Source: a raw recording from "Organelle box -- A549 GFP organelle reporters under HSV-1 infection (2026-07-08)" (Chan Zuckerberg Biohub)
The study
Live A549 human lung adenocarcinoma cells, each well carrying one GFP-tagged organelle marker (SEC61B, TOMM20, TOMM70, PEX3 or ATP1B3), are left uninfected or infected with mCherry-tagged herpes simplex virus 1 (HSV-1) at MOI 3 and imaged by spinning-disk confocal every 3 h.

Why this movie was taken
It is one infected field (well C5) of 21 filmed with this marker in wells B5 and C5; 14 uninfected fields (A5, D5) are the control. It was not chosen for what it shows and may be uneventful. Top left: ATP1B3-GFP, a plasma membrane marker, as a maximum projection that may not span the cells' whole depth. Top right: label-free phase, one plane. Bottom left: viral mCherry, which fills infected cells, one plane. Bottom right: Hoechst (DNA), one plane. Seven frames, at 0, 3, 6, 9, 12, 15 and 18 h after virus was added; 0.351 µm per pixel. Fluorescence is shown at gamma 0.7 with fixed contrast; the brightest parts can saturate. Bleaching, drift and focus are uncorrected. Cells can move, divide or detach unseen between frames.

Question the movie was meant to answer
How, if at all, do the ATP1B3 signal, cell shape, nuclei and viral mCherry change over 18 h after HSV-1 is added?

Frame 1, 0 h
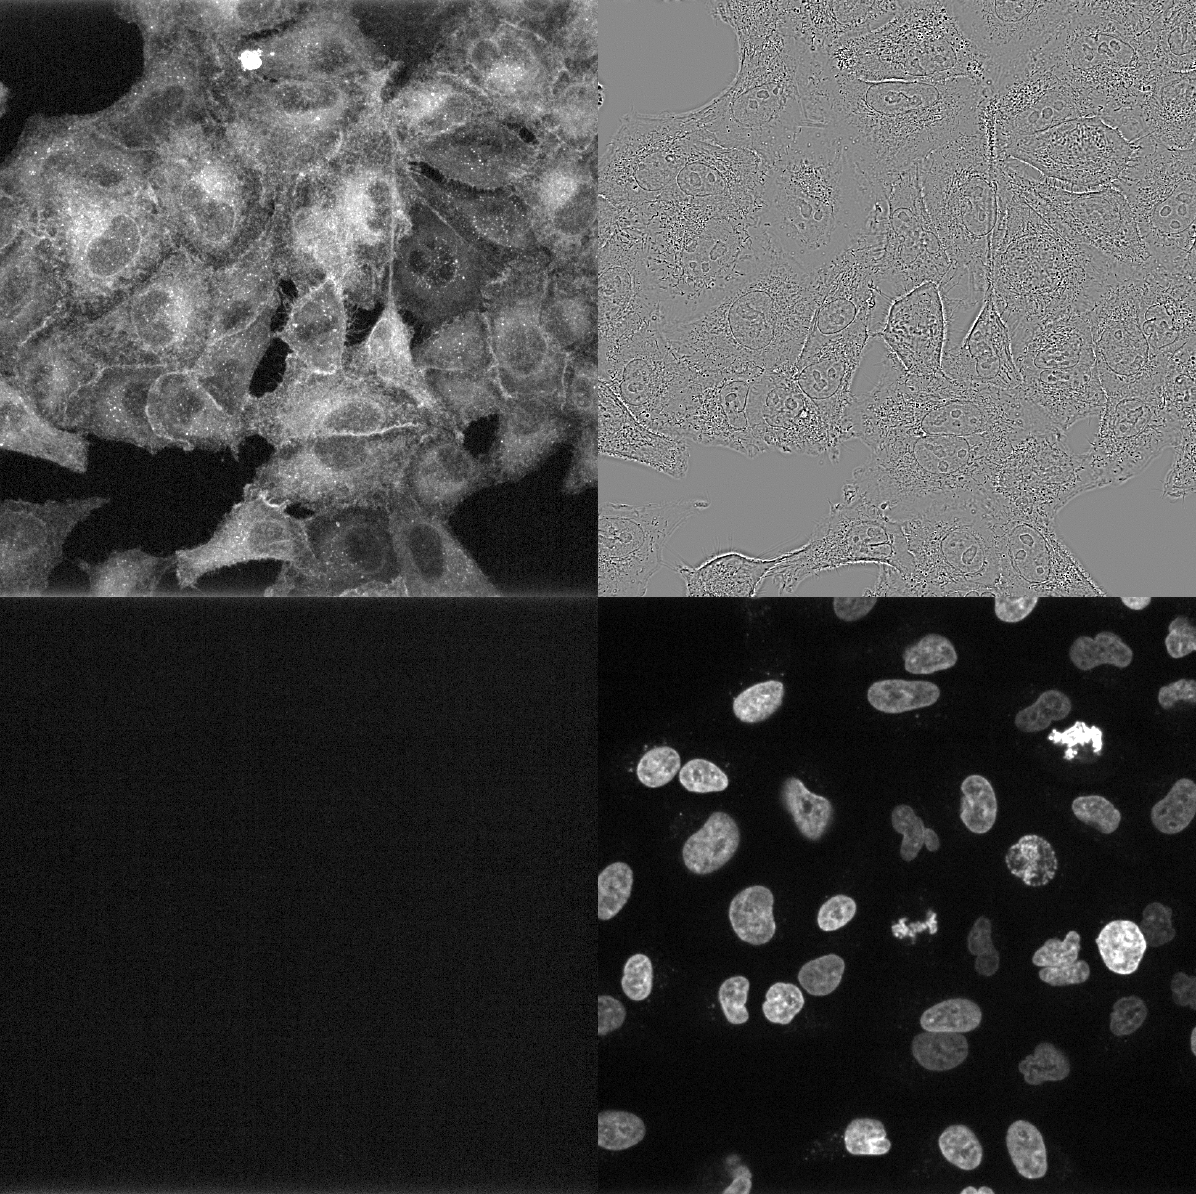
These A549 cells are lung epithelial tumour cells growing as a patchy, proliferating sheet. ATP1B3 is the β3 subunit of the Na⁺/K⁺-ATPase; in other work, β subunits help the catalytic α subunit leave the ER and reach the plasma membrane, where the pump maintains the ion gradients behind membrane potential and cell volume. Here ATP1B3-GFP lines cell contacts and fine processes spanning gaps, and gives a hazy signal across the cell surfaces. The brighter perinuclear signal and scattered puncta are probably secretory and endosomal pools, though the projection also adds signal where cells are thick.

The experiment asks what HSV-1 does to this membrane and to the cell beneath it. From other work, the virus delivers its DNA to the nucleus, replicates there, suppresses host protein synthesis and buds through host membranes; mCherry should report viral gene expression.

At 0 h the cells are in their baseline state. No mCherry rises above background, as expected before viral expression. Most cells are flat and spread, with textured interphase nuclei, some lobed. The sheet is still cycling: two cells hold condensed chromosomes, one of them drawn in and tethered by ATP1B3-rich fibres, probably retraction fibres, and a third has the speckled chromatin of apparent prophase.

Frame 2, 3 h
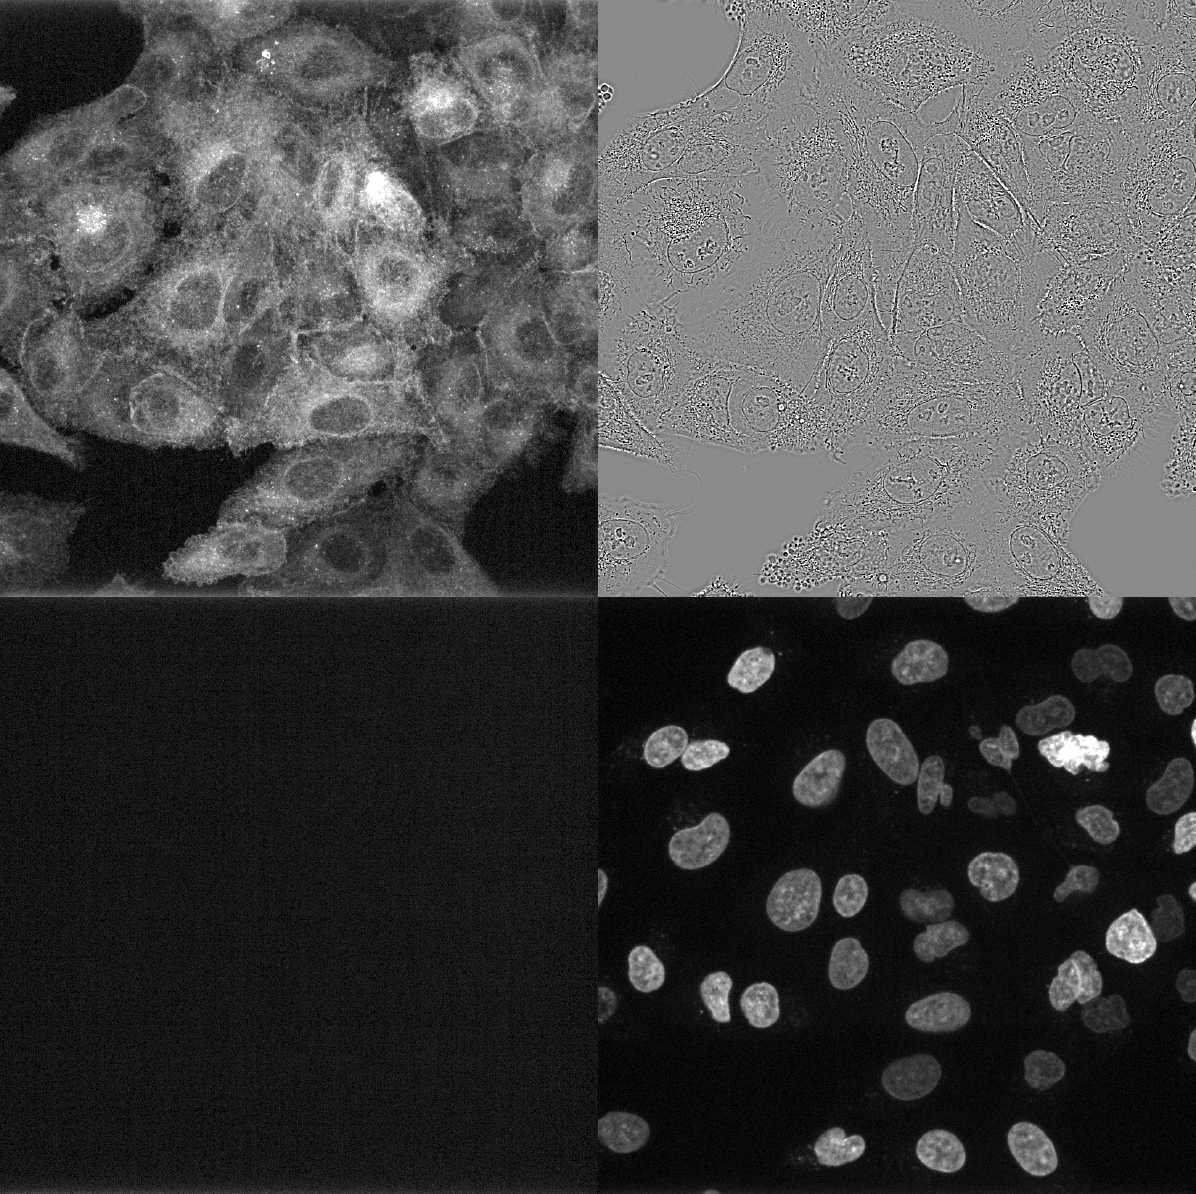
The sheet is still dividing and moving, and no viral mCherry rises above background. At 3 h this does not show that the cells are uninfected: entry, early transcription and fluorophore maturation all take time.

The drawn-in mitotic cell from 0 h has probably exited mitosis. Two irregular interphase nuclei now lie close together near its position, its condensed chromosomes are gone, and spread cells have filled the neighbouring gaps. Nearby, a fine Hoechst-positive thread joins two small, misshapen nuclei, one with a micronucleus-like fragment beside it. This looks like a chromatin bridge from faulty segregation, which is common in aneuploid tumour lines, but its parent cell cannot be identified. The other chromatin mass has spread from about 140 to 260 µm² and turned lumpy without separating into two sets, so this cell may be leaving mitosis without having segregated its chromosomes.

ATP1B3-GFP still marks contacts and surfaces, only about 9% dimmer, as in uninfected fields over the same interval. A few cells have brighter juxtanuclear patches, perhaps Golgi or endosomal pools or simply greater thickness. Nothing here is specific to infection.

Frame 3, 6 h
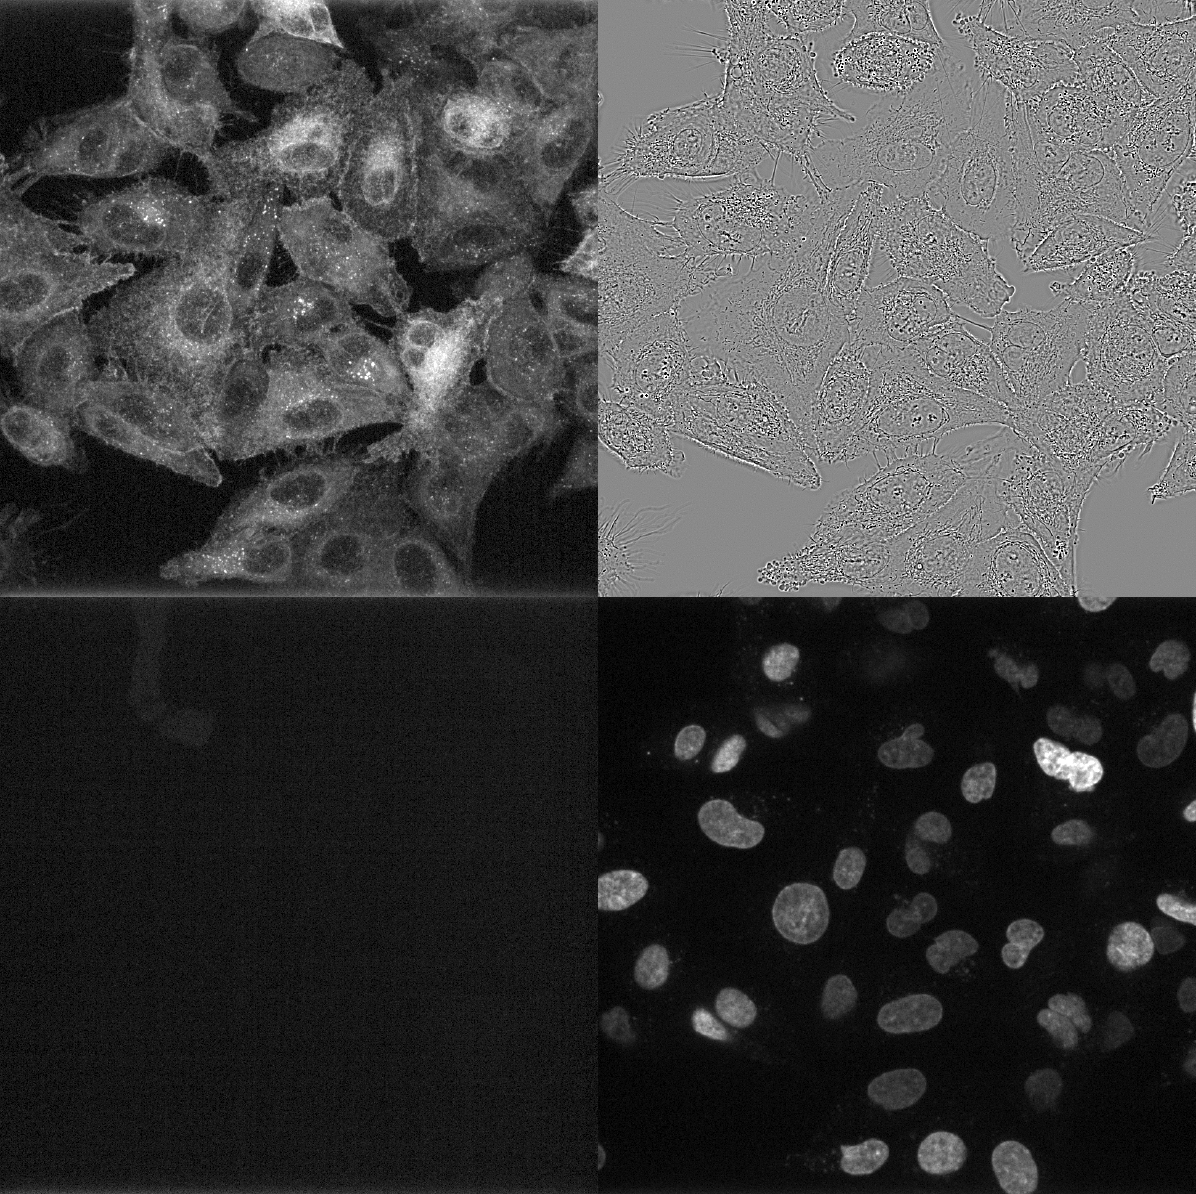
The first detectable viral gene expression now appears: an elongated cell at the upper left edge of the sheet has faint mCherry, nearly as strong along its shaft as in a bulge at its end. The bulge holds its own dim nucleus, so it may be part of this cell or a second cell joined to it. Their neighbours stay at background. At MOI 3 most cells should receive virus, so these are probably just the earliest to express; the others may be infected but below detection.

The sheet is also loosening. Gaps have opened between cells, with ATP1B3-rich retraction fibres spanning some. Bright ATP1B3 puncta, often clustered beside the nucleus, stand out more as the surface haze weakens: mean ATP1B3 over cell areas is about a third below its 0 h level. Uninfected fields imaged the same way lose only 15–21% and spread into their gaps instead, so bleaching and imaging stress do not account for all of this. Because most affected cells lack visible mCherry, an early effect of infection is the likelier reading, through reduced pump supply, endocytosis or thinning.

The mass that was condensed at 0 h has relaxed into two broad, textured, touching lobes with smooth outlines in a flat cell. That fits exit from mitosis without complete separation. Only a short stub of the chromatin bridge remains on one nucleus.

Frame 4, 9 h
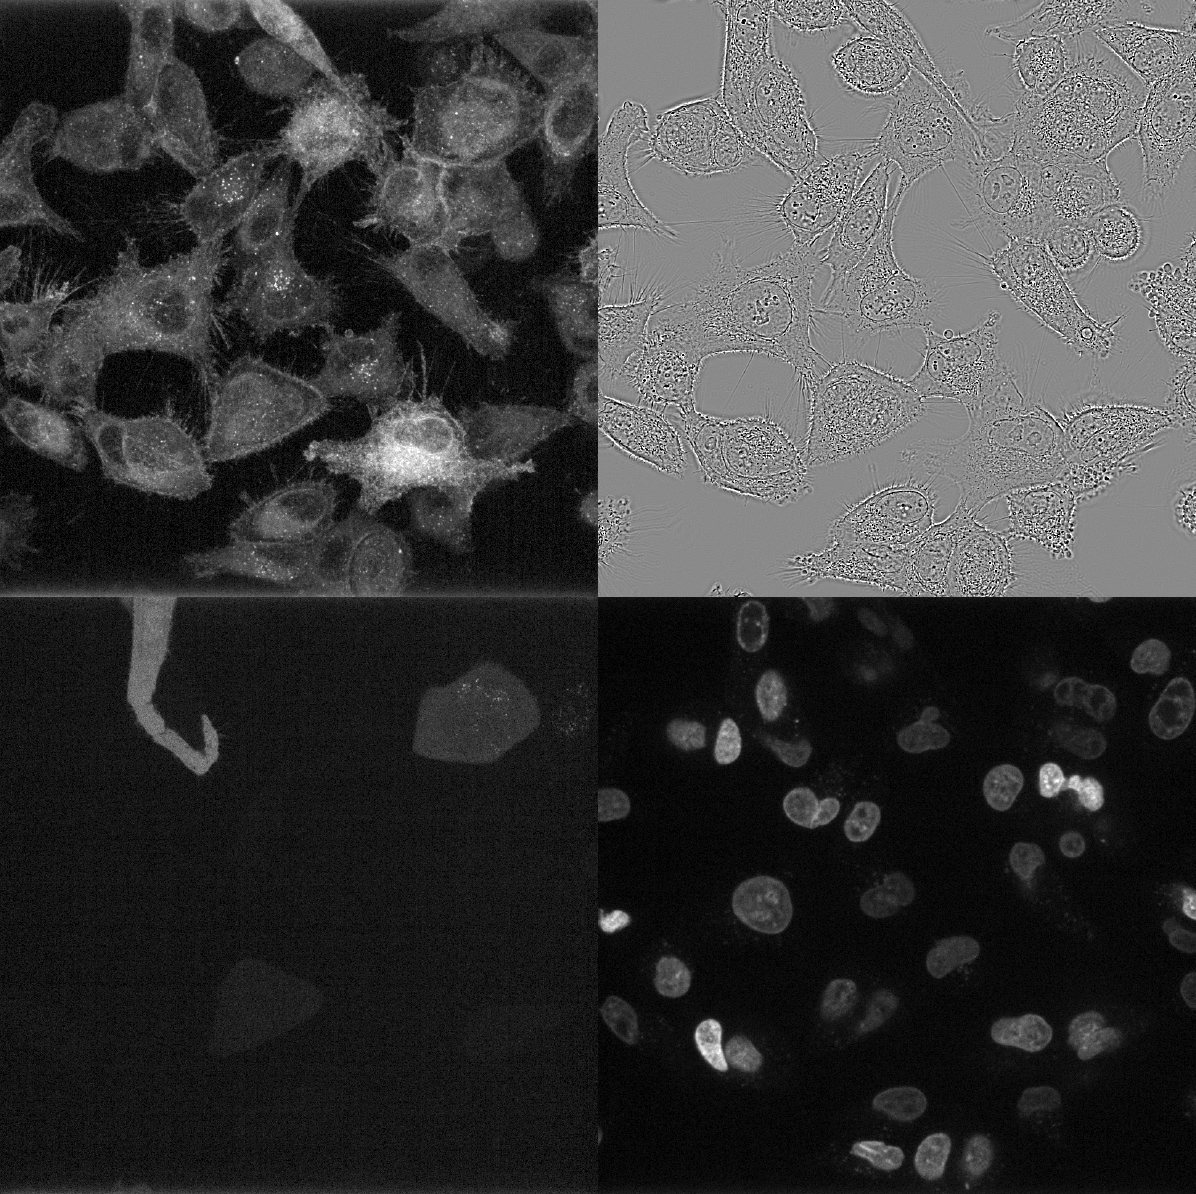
Viral gene expression is intensifying and appearing in more cells, still asynchronously. mCherry has risen sharply in the first cell, and a broad polygonal cell and a fainter triangular one now express it; a flat cell near the triangular one shows a trace. Fine mCherry puncta have appeared in the polygonal cell and in a neighbour with almost no diffuse signal; they could be viral assemblies, aggregates or lysosomes. The bulge of the first cell has narrowed into a hooked process that still contains a nucleus, and a second nucleus lies along the shaft. An ATP1B3 line crosses the bend, yet both parts hold the same mCherry level, so this is either two joined cells or one binucleate cell. The shaft nucleus has a Hoechst-rich rim and dark interior, and the polygonal cell's nucleus has dark holes. Viral replication compartments that displace host chromatin could produce this, although nucleoli also exclude Hoechst.

The sheet has retracted further: cells cover about 68% of the field, down from about 83%, and bristle with ATP1B3-rich retraction fibres. Uninfected fields gain cover over the same time, so the retraction goes with virus exposure even though many retracting cells lack visible mCherry. ATP1B3 persists at edges and in puncta, and mCherry-positive cells are no dimmer than the rest.

The lobed chromatin has drawn into smaller bodies, two of them joined by a neck. Its cell stays spread with an intact ATP1B3 margin, so a deformed nucleus after failed division is as likely as fragmentation and death.

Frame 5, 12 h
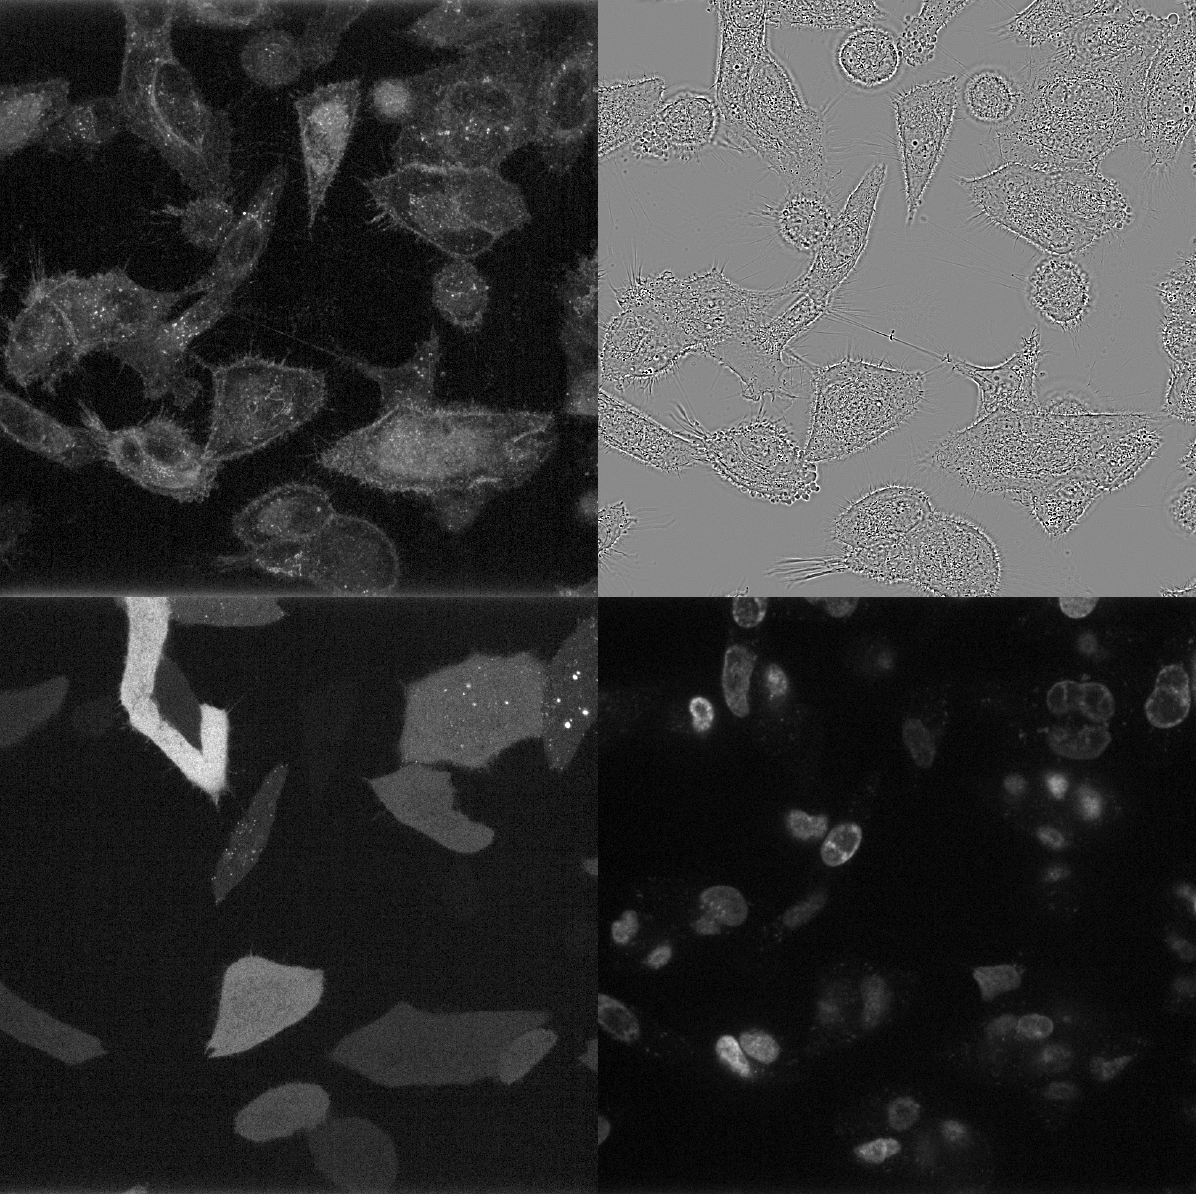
Viral gene expression has now spread across much of the field: about 15 cells contain clear mCherry and several more a trace, together over 40% of the cell-covered area. The hooked cell remains strongest, while the triangular cell has brightened sharply. That cells differ so much suggests staggered onset or different viral doses; in other HSV-1 work, onset under a common protocol varied by more than 3 h between cells (PMC5671993). Spread from neighbours cannot be excluded. mCherry puncta are now larger in the polygonal cell and its neighbour and have appeared in the spindle-shaped cell.

Several nuclei show Hoechst-rich rims around dark interiors, including the lobed nuclei of the polygonal cell and the nucleus of the spindle-shaped cell now making mCherry. This strengthens the case for replication compartments pushing chromatin outward, though many other nuclei are too blurred to judge.

The sheet has lost more contacts, leaving a long tether across one gap. Several cells have rounded up, yet most of these show little or no mCherry, so rounding does not track reporter level. The triangular cell retains ATP1B3 at its spiky margin and gains branched internal signal, suggesting membrane folding or altered trafficking rather than wholesale pump loss. The two main chromatin bodies from 9 h are still in the same places, blurred, beneath spread cells with intact ATP1B3 margins, so that cell has not visibly died.

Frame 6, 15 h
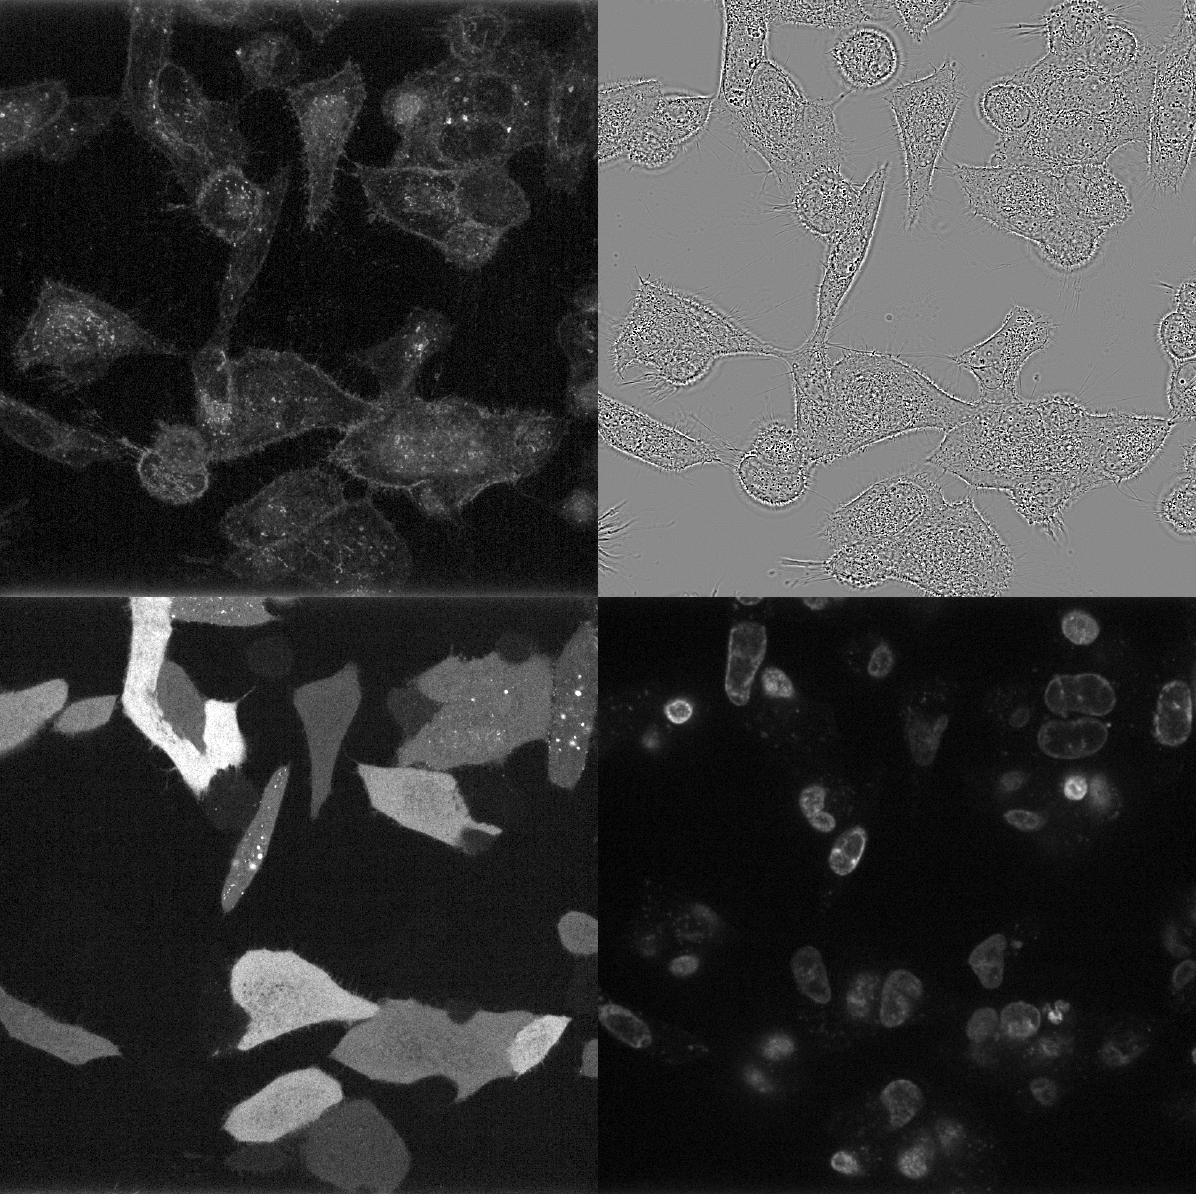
Viral gene expression is still rising in cells already making mCherry and starting in others. The kite-shaped cell, near background at 12 h, is now clearly positive, and the spindle cell's mCherry puncta are larger and brighter, perhaps reporter collecting in aggregates or degradative compartments. Late onset could mean delayed first-round infection or, less certainly, secondary spread.

The polygonal cell's paired nuclei now have smooth, sharp Hoechst rims around dim interiors, as do several other nuclei. This supports replication compartments displacing chromatin, though sharper focus may help.

Expressing cells can remain spread and motile: the triangular cell has extended a tapering process to its broad neighbour, closing the gap. Conversely, the cell beside it has rounded up with almost no mCherry, so rounding still does not track reporter level; infection with blocked expression or unrelated stress could explain it.

ATP1B3 persists at margins and fibres. The kite cell's diffuse signal has become dimmer and more punctate, part of a decline across the field: mean ATP1B3 over cell areas is now about 70% below 0 h, against 16–23% at most in uninfected fields. The puncta stand out mainly because the haze around them fades, so a net loss of tagged pump or thinning explains this better than movement into puncta alone.

